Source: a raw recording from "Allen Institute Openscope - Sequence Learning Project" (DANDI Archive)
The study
Head-fixed mice on a running wheel passively watch three 2 s natural movie clips (A, B, C) while two-photon microscopy images four visual cortical areas at two depths each. Random-order sessions come before and after training on a fixed A-B-C sequence. The study asks whether cortical neurons come to predict a learned sequence, and whether this is common to several areas.

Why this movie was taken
It is one of many recordings, not chosen for what it shows, from a random-order session with no earlier training on record. Awake female mouse 688425 (Cux2-CreERT2;Camk2a-tTA;Ai93), primary visual cortex, 275 µm deep, 9 min into the session. GCaMP6f in upper-layer excitatory neurons brightens when a cell fires. Left: fluorescence. Right: same field as dF/F against each pixel's median in this clip, 0% (black) to +122% (white); decreases are not shown. Flickering speckle is noise. Four raw frames averaged per frame, about 0.42 s apart, 0-59.32 s; smoothed; 1.19 µm pixels. Onsets (s): grey -1.2, B 0.8, A 2.8, C 4.8, B 6.8, grey 8.8, B 10.8, C 12.8, A 14.8, grey 16.8, B 18.8, A 20.8, grey 22.8, A 24.8, C 26.8, grey 28.8, A 30.8, A 32.8, C 34.8, grey 36.8, B 38.8, C 40.8, B 42.8, B 44.8, C 46.8, grey 48.8, 50.8, 52.8, A 54.8, grey 56.8, C 58.8. Running 5-16 cm/s throughout.

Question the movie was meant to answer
Which cells change in fluorescence, when, and is this related to the clips, grey screen or running?

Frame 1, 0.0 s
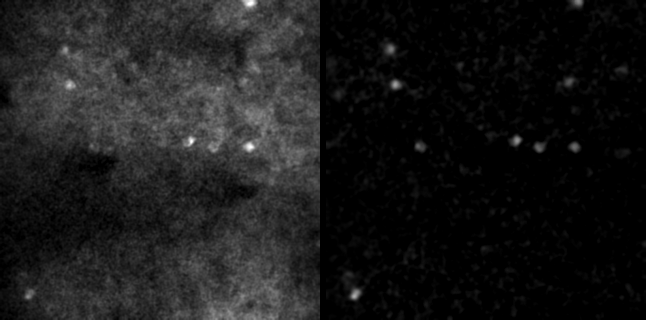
This is a sheet of excitatory neurons in the upper layers of mouse primary visual cortex. They receive visual drive from thalamus and neighbouring cortical cells, along with feedback from higher areas and modulatory input linked to running. When one of them spikes, calcium enters through voltage-gated channels and binds GCaMP6f, so the cell body brightens within tens to hundreds of milliseconds and then fades over roughly a second. In other V1 recordings, upper-layer firing is sparse and each cell prefers particular image features, so each clip should recruit its own small subset. With clips in random order and no training on record, this clip tests sensory responses before any learned prediction.

The mouse is running and has been viewing grey for 1.2 s. Most of the network is quiet, but about nine scattered cell bodies stand above their own medians, including a row of three mid-field, a pair in one upper corner and one near the opposite lower edge. Their calcium could be left over from the preceding stimulus, or reflect a response to grey onset or spontaneous or running-related firing; one frame cannot separate these. The diffuse glow between somata is probably neuropil, dendrites and axons, and the dark patches are probably shadows of blood vessels.

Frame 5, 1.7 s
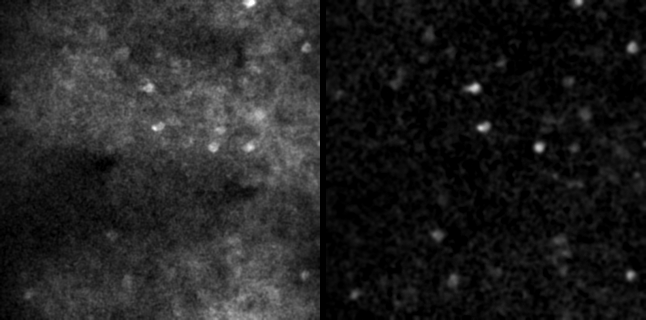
The active subset turns over as grey gives way to clip B at 0.8 s, but the two strongest events begin before the clip. By 0.4 s, still in grey, the middle cell of the mid-field row and a bright spot beyond the row's near end, possibly two touching cells, rise steeply. They stay high through 1.3 s and are dimmer by 1.7 s, as expected if a burst ended and calcium was cleared. Clip B cannot have started these events; spontaneous, running-related or late grey-period firing could have.

About 0.9 s into B, another group stands out: a cell above that spot, already faintly active before the clip, two near one lateral edge and a dimmer one in the lower field. The diffuse signal between somata also rises, probably shared synaptic input in neuropil, though slight tissue movement could contribute. B may drive this, but repeats must show it. The upper-corner pair has faded, consistent with leftover calcium from earlier firing.

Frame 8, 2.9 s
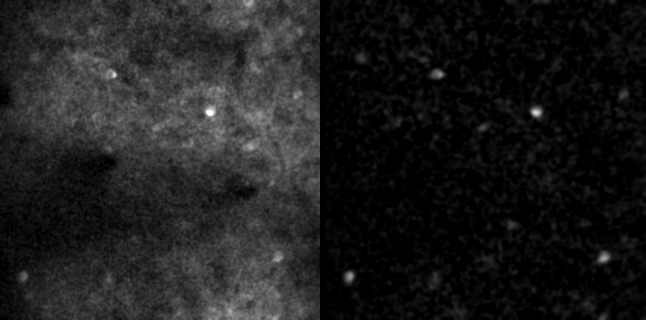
Late in clip B, activity passes to a different small group of neurons, consistent with cells tuned to different image features as the movie unfolds, although spontaneous or running-related firing remains possible. The cells that stood out 0.9 s into B fade by 2.1 s, the mid-field pair that began firing in grey follows by 2.5 s, and by 2.9 s only faint traces remain. Their decay fits spiking having stopped while calcium is cleared.

The strongest new event is a cell just above the middle of the mid-field row: inconspicuous at 2.1 s, very bright at 2.5 s and still bright at 2.9 s, so probably a brief burst. A lower-field cell rises with it, while an upper-field cell starts weakly and strengthens. A cell in the opposite lower corner is faint at 2.1–2.5 s and clear by 2.9 s.

All four had begun before A appeared at 2.8 s, so A did not initiate them. At 2.9 s, too little time has passed to judge A's own response.

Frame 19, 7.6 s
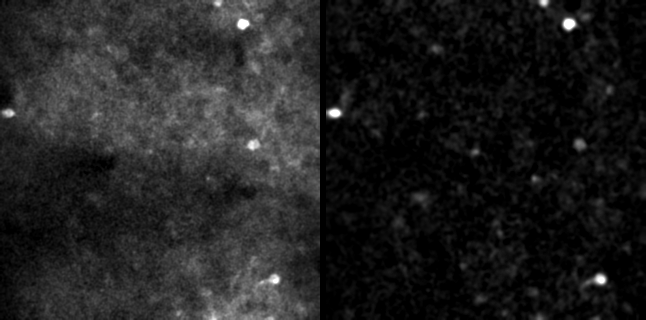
Activity passes between small groups of neurons through A, C and into B, but one upper-field cell holds its signal across both transitions. The late-B group has mostly faded by 3.8 s. A new group has appeared by 3.4 s, 0.6 s into A, and one of its members, an upper-left cell, is the brightest at 3.8 s. By 4.6 s, still in A, the persistent upper-field cell has switched on with a bottom-edge cell. It stays very bright to 7.6 s, too long for one brief GCaMP6f transient, so it probably keeps firing or bursts repeatedly. No single clip explains that; running, internal state or features shared across clips might.

Other cells are briefer. At 5.5–5.9 s, early in C, a lateral-edge cell and two just below mid-field stand out, and by 6.7 s these have largely faded. A left-side cell bursts at 6.3 s, 1.5 s into C. The edge cell is bright again 0.8 s into B, probably a second burst, so it is not exclusive to C. A lower-field neuron lights up with a short attached process, probably a dendrite. The B repeat is too young to test the late-B group.

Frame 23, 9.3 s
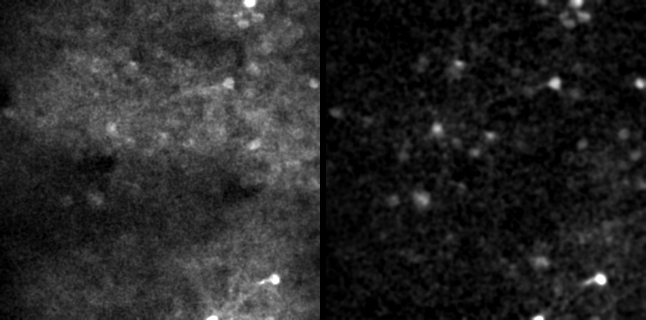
As clip B ends and grey returns at 8.8 s, one set of neurons falls silent and a larger one starts firing. The persistent upper-field cell dims from 8.4 s, still in B, so grey did not cause its decline; the lateral-edge cell follows by 8.8 s. A neuron right of mid-field peaks at 8.0–8.4 s, then decays as after a brief burst. No late-B group as strong as the first time is obvious, weak evidence against a reliable response to B.

By 9.3 s, about 0.5 s into grey, several cells are newly bright, including an upper-field neuron with a thin process, probably a dendrite. Diffuse signal also rises across the whole field, with an extra patch in one lower region; shared synaptic input to neuropil could do this, but so could slight tissue movement. Clip offset or grey onset may drive this, but a few members, including neighbours of the persistent cell, were visible by 8.8 s, and running or spontaneous firing remains possible. The lower-field cell and its process brighten again, implying renewed spiking. Later grey onsets will test this.

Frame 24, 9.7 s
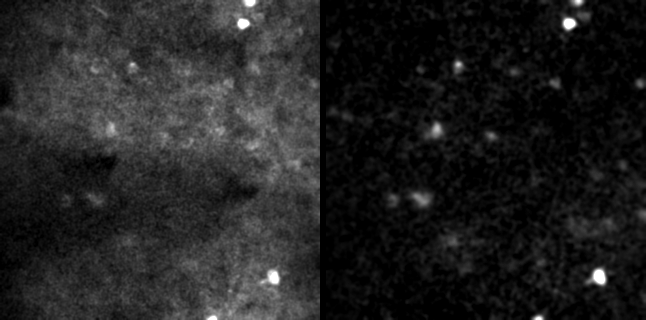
About 0.9 s into grey, the network is already narrowing to a smaller active set, so most of the firing around grey onset was probably brief. The upper-field neuron with the thin process drops by more than half within 0.4 s. The lateral-edge cell and a lower-field cell also dim, fitting bursts that ended with calcium being cleared. The long-active upper-field cell does the opposite: it had dimmed through grey onset and is now back at full brightness, so it has started a new bout of spiking while the screen stayed grey. Its firing therefore does not need a clip.

The bright lower-field neuron stays strongly active, but its process dims. Thin dendrites usually clear calcium faster than somata, though a slight tissue shift could also carry the process out of focus and exaggerate the fading elsewhere. Several left-side and mid-field cells hold their signal, and the diffuse lower patch persists weakly as the field-wide glow subsides. These mixed time courses argue against one shared grey response; offset responses, running-related and spontaneous firing remain possible.

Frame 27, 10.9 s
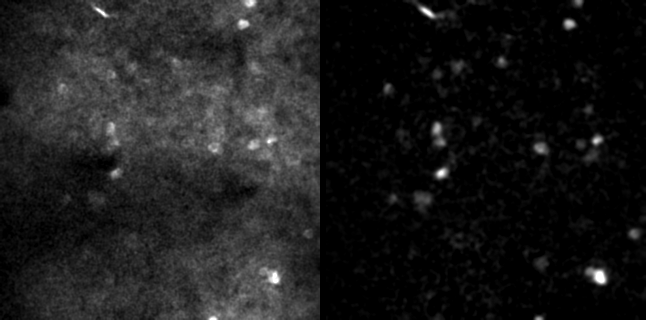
The active set stays small through the last of the grey, then turns over abruptly around clip B's onset at 10.8 s. During grey, a left mid-field neuron climbs to a peak at 10.5 s, so it was probably still adding spikes without a clip, while the diffuse lower patch fades as its input wanes. A far-left cell and a few right-side cells rise weakly by 10.5 s, so B did not start those.

By 10.9 s, several cells are newly bright, including one below the left mid-field neuron, two right of mid-field and one beside the persistently active lower-field cell. An isolated thin process near the upper edge, probably a dendrite, was already faint at 10.5 s, in grey, and now brightens sharply, so B may add to it but probably did not start it. The left mid-field neuron dims, and the long-active upper-field cell dips briefly. The timing allows a fast response to B in the other cells, but spontaneous firing is equally possible this early. The lower-field cell's process disappears while its soma stays bright, so a slight focal shift may contribute.

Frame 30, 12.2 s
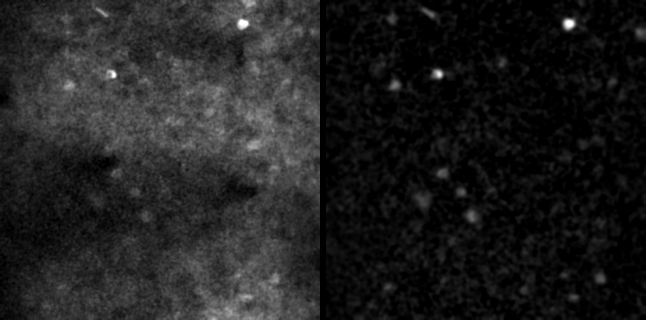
During clip B most of the active network falls quiet, leaving two upper-field neurons dominant. The cells that lit around clip onset mostly fade by 11.8 s, including the two right of mid-field, so that was probably a brief volley rather than sustained drive by B. The lower-field cell declines steadily until only a trace remains at 12.2 s, as expected if its long spiking stopped and calcium was cleared. The cell below the left mid-field neuron fades later, so it probably fired a little longer. The thin dendrite-like process is still bright at 11.4 s, then dims.

One of the two dominant cells is the long-active upper-field neuron, back at full brightness by 11.4 s after its dip; it was already firing in grey, so B did not recruit it. The other, a left upper-field cell, rises by 11.4 s, peaks at 11.8 s and is already dimming at 12.2 s, fitting a burst about 0.6–1 s into B. It was also one of the cells lit late in the first B, but about a second further into the clip, and it fired early in C at 5.0–5.9 s. That shifting timing argues against a response to one image in B. A few weaker cells then appear below mid-field.

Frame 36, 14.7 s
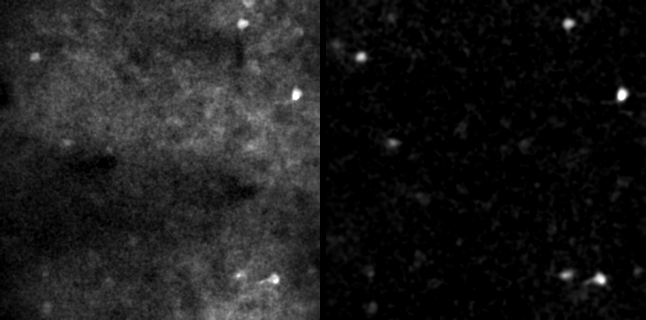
During clip C, firing builds in a lateral-edge neuron and in the lower-field neuron with the attached process, while other cells fire only briefly. The edge cell is faint at 12.6 s, before C, clear by 13.0 s, dips at 13.5 s and is very bright by 14.3–14.7 s, suggesting at least two bouts of spiking. It lies on the opposite edge from the cell that fired in the first C, and was only briefly bright near that clip's end.

A better candidate for a C response is one of the two cells just below mid-field. It lit 0.3–1.5 s into the first C and fires again from 13.0 to 13.9 s, 0.2–1.1 s into this one. Two trials could still match by chance.

The lower-field soma brightens from 13.0 s, and by 14.3 s its process reappears as the soma intensifies, consistent with strong spiking invading a dendrite; a neighbour joins in. A mid-field cell bursts at 13.5 s and is nearly gone by 14.3 s. The long-active upper-field cell stays bright to 14.3 s, from grey through B and most of C, so no clip explains it. An upper-left neuron jumps up by 14.7 s, just before A, so A probably did not trigger it.

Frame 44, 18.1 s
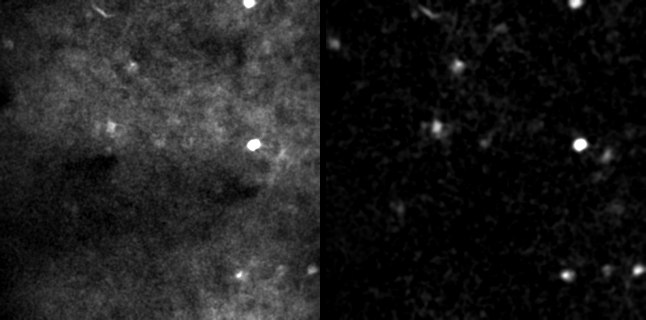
Clip A coincides with a near-silencing of the cells active in C, and the following grey brings a new set of neurons. The lateral-edge and process-bearing lower-field cells are still bright at 15.1 s but weak by 16.0 s, so their spiking probably stopped around the C-to-A switch. The upper-left cell that fired about 1 s into the first A fires again at 15.6 s, 0.8 s into this one, a possible A response. A top-edge neuron is very bright by 16.8 s and still high at 18.1 s; A might have recruited it, but cannot alone explain its persistence. A field-wide dip at 16.4–16.8 s may hide weaker cells.

In grey, the neuron right of mid-field that burst at 8.0–8.4 s rises from 17.2 s and fires very strongly, a neighbour weakly, and the process-bearing cell's neighbour fires again without it, so that pair is only loosely coupled. By 18.1 s two left-side cells join, the same two that were bright through the earlier grey, and the dendrite-like process near the upper edge brightens with them, before B. A soma beside it had flashed at 17.2 s. This partial return of an earlier group may follow grey or A's offset, but running-related or spontaneous firing fits too.

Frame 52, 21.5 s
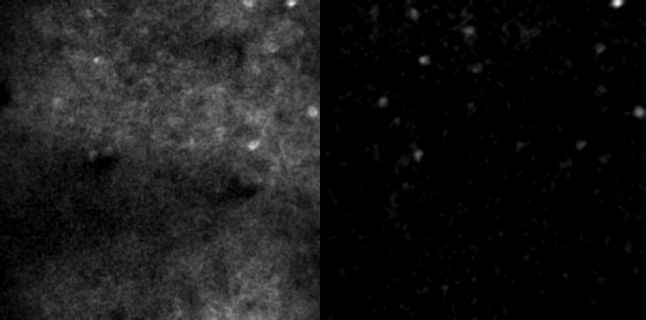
Activity passes from the late-grey group through clip B to a sparse set early in A, and few of these changes fit a simple response to a clip. The neuron right of mid-field stays very bright from grey to 20.2 s, then falls steeply to a trace by 21.5 s. It probably kept spiking for over 2 s, and B cannot have started it. The dendrite-like process peaks at 18.5 s, still in grey, then fades. The soma beside it, which flashed at 17.2 s before the process lit, brightens a second time at 19.4–19.8 s as the process fades. Their signals rise at different times, so they may belong to different cells.

The process-bearing cell's neighbour fades by 19.4 s and returns at 19.8 s, probably a new burst. A left-side cell flashes at 20.2 s. An upper-corner neuron appears from 19.8 s and outlasts the switch, so A did not recruit it.

By 21.5 s, 0.7 s into A, an upper-left and a lateral-edge cell stand out. The upper-left cell is the one that fired 0.6–1 s into both earlier A clips, so it is now the better candidate A responder. A field-wide dip may exaggerate the quiet elsewhere.

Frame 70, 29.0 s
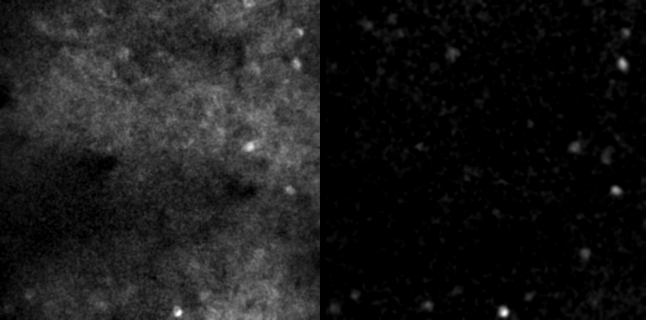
Two presentations of A, about 4 s apart, share one upper-left neuron but otherwise recruit largely different cells. The lateral-edge cell fades by 22.3 s and does not return in the second A. The upper-left cell strengthens late in the first A and a touching neighbour lights up. By 24.0 s, in grey, the neighbour alone is very bright, so the two are separate cells with different spike timing. In the second A the upper-left cell is weak at 25.2 s, bright at 25.7 s, 0.9 s into the clip, and gone by 26.5 s. It has now fired roughly 0.5–1 s into four A clips, though also in C, B and grey, so it is at most a preferring cell. A right-and-lower group, bright 1.9 s into the first A, is not clearly seen again.

An upper-corner cell is already intense at 26.5 s, before C, and dims by 29.0 s; its neighbour joins during C and outlasts it. The cell below mid-field that fired early in both previous C clips flashes again at 27.8 s, 1.0 s into this one, a third match. The process-bearing cell stays quiet, against reliable C drive of it. A bottom-edge cell, active since 25.7 s, wanes by 28.2 s and rises again from 28.6 s, before grey, so grey did not trigger it.

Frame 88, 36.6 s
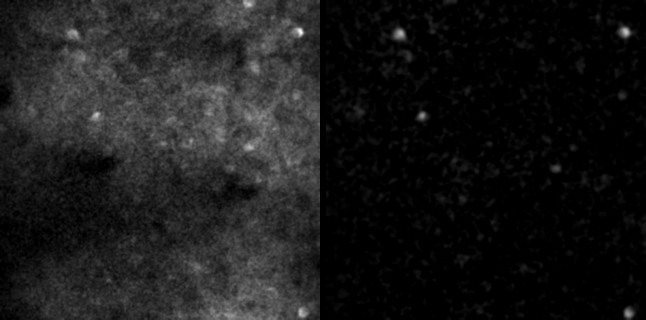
Two presentations of A back to back recruit partly the same neurons early on, then diverge. During grey, the bottom-edge cell falls almost to baseline by 30.3 s while a right-side cell strengthens and two left-side cells join, all before A starts at 30.8 s. A field-wide dip may hide weaker cells.

By 31.6 s, 0.8 s into A, an upper trio is bright. One fades by 32.0 s but fires again at 33.2 s, 0.4 s into the second A, much the same phase as before; it had also fired through the previous C, so it is not A-specific. A second stays lit across the switch and is brightest at 33.2 s, and the third just fades. None is strong at 34.1 s, although one had peaked near that phase of the first A, and the upper-left A candidate is silent in both. Adaptation to repetition could contribute. A dim upper-left soma with a thin process appears at 33.7 s.

Activity is sparse 0.5 s into C. Then the left-side cell that fired 1.5 s into the first C bursts at 36.2 s, 1.4 s into this one, and an upper-left cell follows at 36.6 s, with two at right-hand corners. The upper-corner one also fired around the previous C, but had started before it, so C selectivity there is doubtful.

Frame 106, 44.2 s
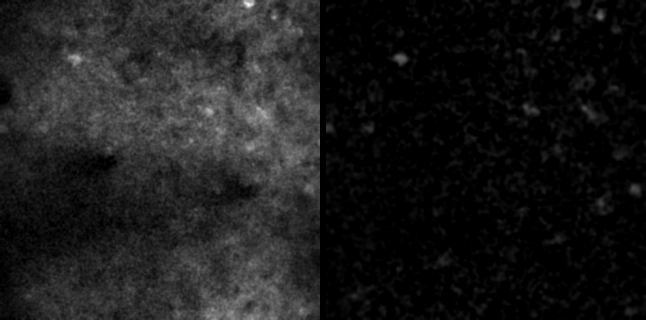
C now gives the best evidence so far of a repeatable clip response. The left-side cell bursts at 42.1 s, 1.3 s into C, and the upper-left and lower-corner cells peak at 42.5 s, 1.7 s in. In the previous C the left-side cell also fired first, at 1.4 s, and the upper-left one at 1.8 s, with a weaker flash of the latter 1.8 s into the C before that. The left-side cell had also fired 1.5 s into the first C. Such tight timing suggests that each cell follows a particular moment of the clip. Both were quiet in the second C, and the left-side cell had fired once in A, so the responses are neither obligatory nor exclusive. In other V1 recordings, neurons answer movies with precisely timed but stochastic episodes [PMC8397750]. The upper-corner cell does not clearly return.

B looks less consistent. A lower-field neuron is intense 0.3 s into B, but it had begun at 38.3 s, in grey, so B did not start it. A right-edge cell bright 0.9 s into the very first B fires again 0.7–1.9 s into this one, yet is weak 1.4 s into the next, where a lower-right cell flashes at 43.8 s instead. During grey, a right-side cell and one beside a vessel shadow fire without any clip.

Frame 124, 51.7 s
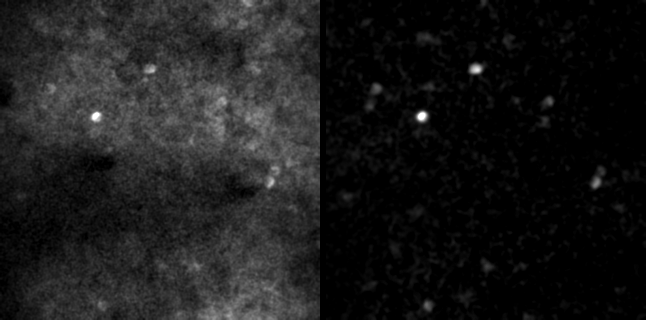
The network falls nearly silent in continuous grey, then fires strongly again, the clearest sign so far that these neurons can be active without a clip. At 50.5 s, 1.7 s into grey, almost no cell stands out, though a slight field-wide dip may exaggerate this. By 51.7 s, two upper-field neurons are intense and a pair beside the vessel shadow and several weaker cells join them. One of the intense pair is the left-side cell that had burst 1.3–1.5 s into several C clips; here it fires harder with nothing on the screen. The 50.8 s onset is grey following grey, so internally generated or running-related firing is more likely than a visual response.

Earlier, an upper-corner neuron active weakly in the first B strengthens in the second and outlasts it into C. The lower-right cell that flashed 1.0 s into the first B flashes again 0.6 s into the second, so the two B clips share at least one cell. A mid-field-right group appears 1.9 s into the repeat and weakens by 1.2 s into C; its brightest member also lit at the previous B-to-C switch.

The candidate C cells all but fail this time: the left-side one is silent and the late upper-left one barely flickers at 48.8 s. The upper-left and left-edge cells bright 0.4 s after C are different neurons.

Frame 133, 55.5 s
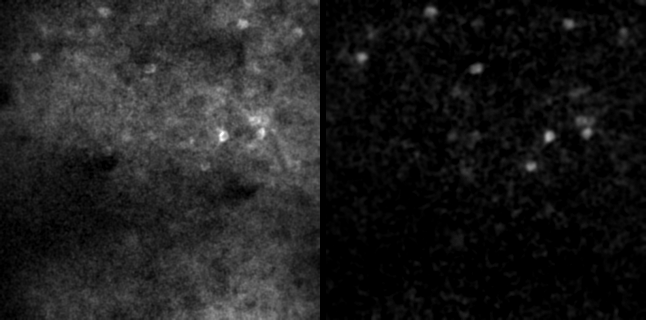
The network keeps firing in relays through four more seconds of grey, then a new group lights up soon after clip A begins at 54.8 s. One intense upper-field neuron stays high to 53.0 s and falls to a trace by 54.3 s, so its spiking probably lasted over a second. The other intense cell and the pair beside the vessel shadow fade within 0.4 s. A far-left upper cell and a top-edge cell are bright at 53.0 s and then decay, while a broad, dim mid-field patch appears by 53.9 s, perhaps a slightly out-of-focus soma or neuropil.

The upper-field cell, or a touching neighbour, flares at 54.7 s, before A, and is dimmer by 55.5 s. By then, 0.7 s into A, several right-side mid-field neurons and scattered upper cells are newly bright. A may drive them, but the earlier upper trio does not clearly return. Running-related or spontaneous firing, or a slight focal shift, could contribute.

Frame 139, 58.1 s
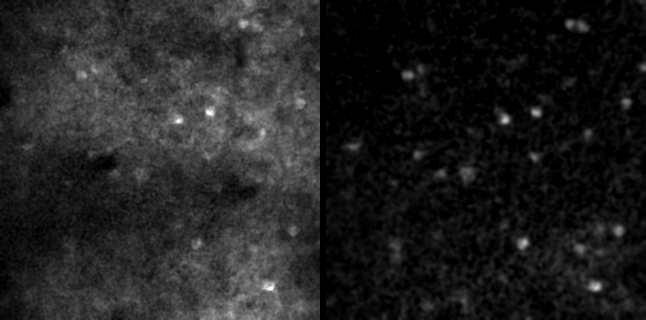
As clip A runs on, firing concentrates in two neurons, then spreads to a new relay of cells in grey. Most of the scattered upper cells fade by 56.0 s, as after brief bursts, while a right-side mid-field neuron and an upper-field neuron, both faint at 55.5 s, become intense and stay so to 57.2 s. They probably fired repeatedly late in A. A thin line beside the right-side soma at 56.0 s is probably its dendrite. The upper-field neuron is the one that stayed bright for much of 4.6–14.7 s, through A, C, B and grey, so its return here is poor evidence of drive by A; it seems prone to long bouts. It is not the top-edge neuron that rose at 16.0 s. A right-edge cell bursts only briefly, at 56.4 s.

Weak mid-field cells are already visible at 56.8 s, too early to credit grey onset confidently. One is very bright by 57.2–57.6 s. By 58.1 s a scattered lower-right group and the upper-field neuron's neighbour are active, before C starts, so spontaneous or running-related firing fits; a slight focal shift may add to the diffuse rise there.

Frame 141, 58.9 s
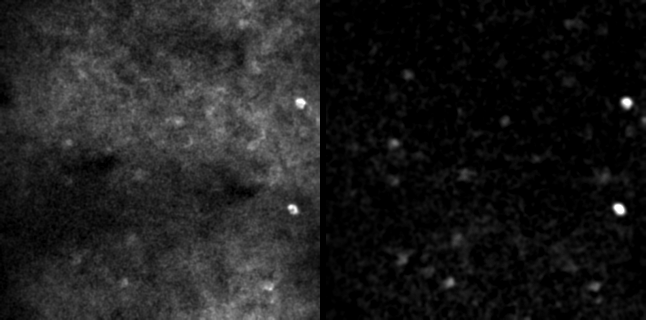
In the last of the grey, firing collapses from a scattered group onto two right-side neurons, which burst before clip C begins at 58.8 s. The upper one, the right-edge cell that burst alone at 56.4 s, is weakly active at 58.1 s and intense by 58.5 s; the lower goes from undetectable to intense in the same 0.4 s. It is not the dim cell just beneath it, which fades as it flares. Such steep rises suggest several closely spaced spikes, and their timing makes C an unlikely trigger. Both remain at the top of the display range at 58.9 s, so continued spiking cannot be told from the start of decay. Shared input, perhaps running-related, could explain their near-synchrony, but so could chance, and the upper cell's earlier solo burst shows they are not always coupled.

The mid-field pair, the top-edge pair and the lower-right group fade, as expected after brief firing. A few weak left-side and lower-left cells emerge by 58.9 s. C is only 0.1 s old, too early to credit them to it or to test the candidate C cells.

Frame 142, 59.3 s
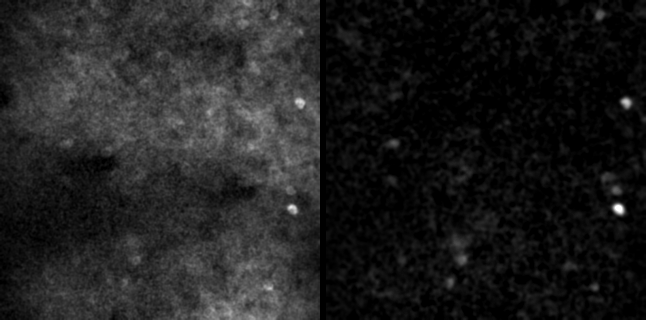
Half a second into clip C, the two bursting neurons begin to go their separate ways and most of the weakly active cells fall quiet. The upper neuron has dimmed clearly, so its burst has probably ended and calcium is being cleared. The lower one is still at the top of the display range, although its raw signal is somewhat weaker, so it probably started from a larger calcium load or fired slightly longer. The weak left-side and lower-left cells that emerged at 58.9 s fade too, which argues against sustained drive by C.

Three cells brighten modestly: one just above the lower burster, one near the upper-right corner and one below mid-field. Their timing allows a response to C, but spontaneous or running-related firing fits equally well. The recording stops before late C, so the candidate late-C cells remain untested here. Overall, sparse, shifting groups fire in clips and grey alike. A few cells return at a set moment of C in some presentations, but none in all; since the mouse ran throughout, running's contribution cannot be isolated.

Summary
Upper-layer excitatory neurons in visual cortex combine visual drive with local, feedback and running-related input. Spikes admit calcium, so GCaMP6f brightens each soma quickly and fades over about a second; isolated spikes are often missed in wide fields [PMC8060029], so a dark cell is not necessarily silent. Throughout the minute, small groups fired and handed activity to others, in clips and grey alike.

Two strong events began in grey before B (0.4 s), and a different group followed late in B (2.5–2.9 s). One upper-field neuron stayed bright from 4.6 to 8.4 s, dimmed around grey onset, and was bright again from 9.7 to 14.7 s and at 56.0–57.6 s, through every kind of stimulus. A neuron right of mid-field stayed bright from 17.7 to 20.2 s, from grey into B. Back-to-back A clips shared early cells (31.6, 33.2 s), then diverged. A left-side cell and then an upper-left cell fired in the same order late in two C clips (36.2–36.6, 42.1–42.5 s). In long grey the network was almost silent at 50.5 s, then fired strongly at 51.7 s. Two neurons burst at 58.5 s, before C, and one had dimmed by 59.3 s.

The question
Partly answered. Most firing follows no clip, but C recruits a few cells at a set moment. Of six complete C clips, the left-side cell fired 1.3–1.5 s in on three, with a weak fourth (6.3, 28.2, 36.2, 42.1 s). The upper-left one fired 1.7–1.8 s in on three (28.6, 36.6, 42.5 s), the first weakly. A cell below mid-field fired in the first second or so of the first three only. Shifting the C onsets to other times never gave three such cells. None followed every C, and the left-side cell fired hardest in grey (51.7–53.4 s), so these are unreliable preferences, as expected of V1's stochastic movie responses [PMC8397750].

A has a weaker hint: another upper-left cell fired roughly 0.5–1 s into the first four A clips (3.8, 15.6, 21.5, 25.7 s) and none of the last three, but also at other times. B has no firm responder. Grey has one hint: the same two left-side neurons are active at 9.3–10.9 and 18.1–18.9 s, late in grey, but not in other greys. Coarse 3 s running averages fall as the number of active cells rises (rank correlation −0.54), but both drift slowly, and allowing for drift leaves no clear relation. Running was continuous, so its effect stays open.

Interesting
1. Some neurons stay bright for seconds across stimulus changes, one of them for about 10 s in its first two bouts. This could reflect recurrent input or internal state. The persistence is clear; its cause is not. Spike inference, pupil and fine running traces, and many repeats would test it.

2. A thin process near the upper edge brightens in late grey (10.5–10.9 and 18.1–18.5 s), while the soma beside it fires just before and after (17.2 and 19.4–19.8 s). It could be a dendrite with local calcium events, or belong to a cell whose soma lies out of plane. I am moderately sure it is a neurite, unsure which kind. Multi-plane imaging or sparse labelling with reconstruction would tell.

3. Neurons fire together, then apart: the process-bearing cell's neighbour fires alone at 18.1 s, and of two right-side cells that burst together at 58.5 s, one had burst alone at 56.4 s. Partly shared input is possible, chance equally so. Correlations over the full session against time-shuffled data, then paired recordings or holographic stimulation, would test this.

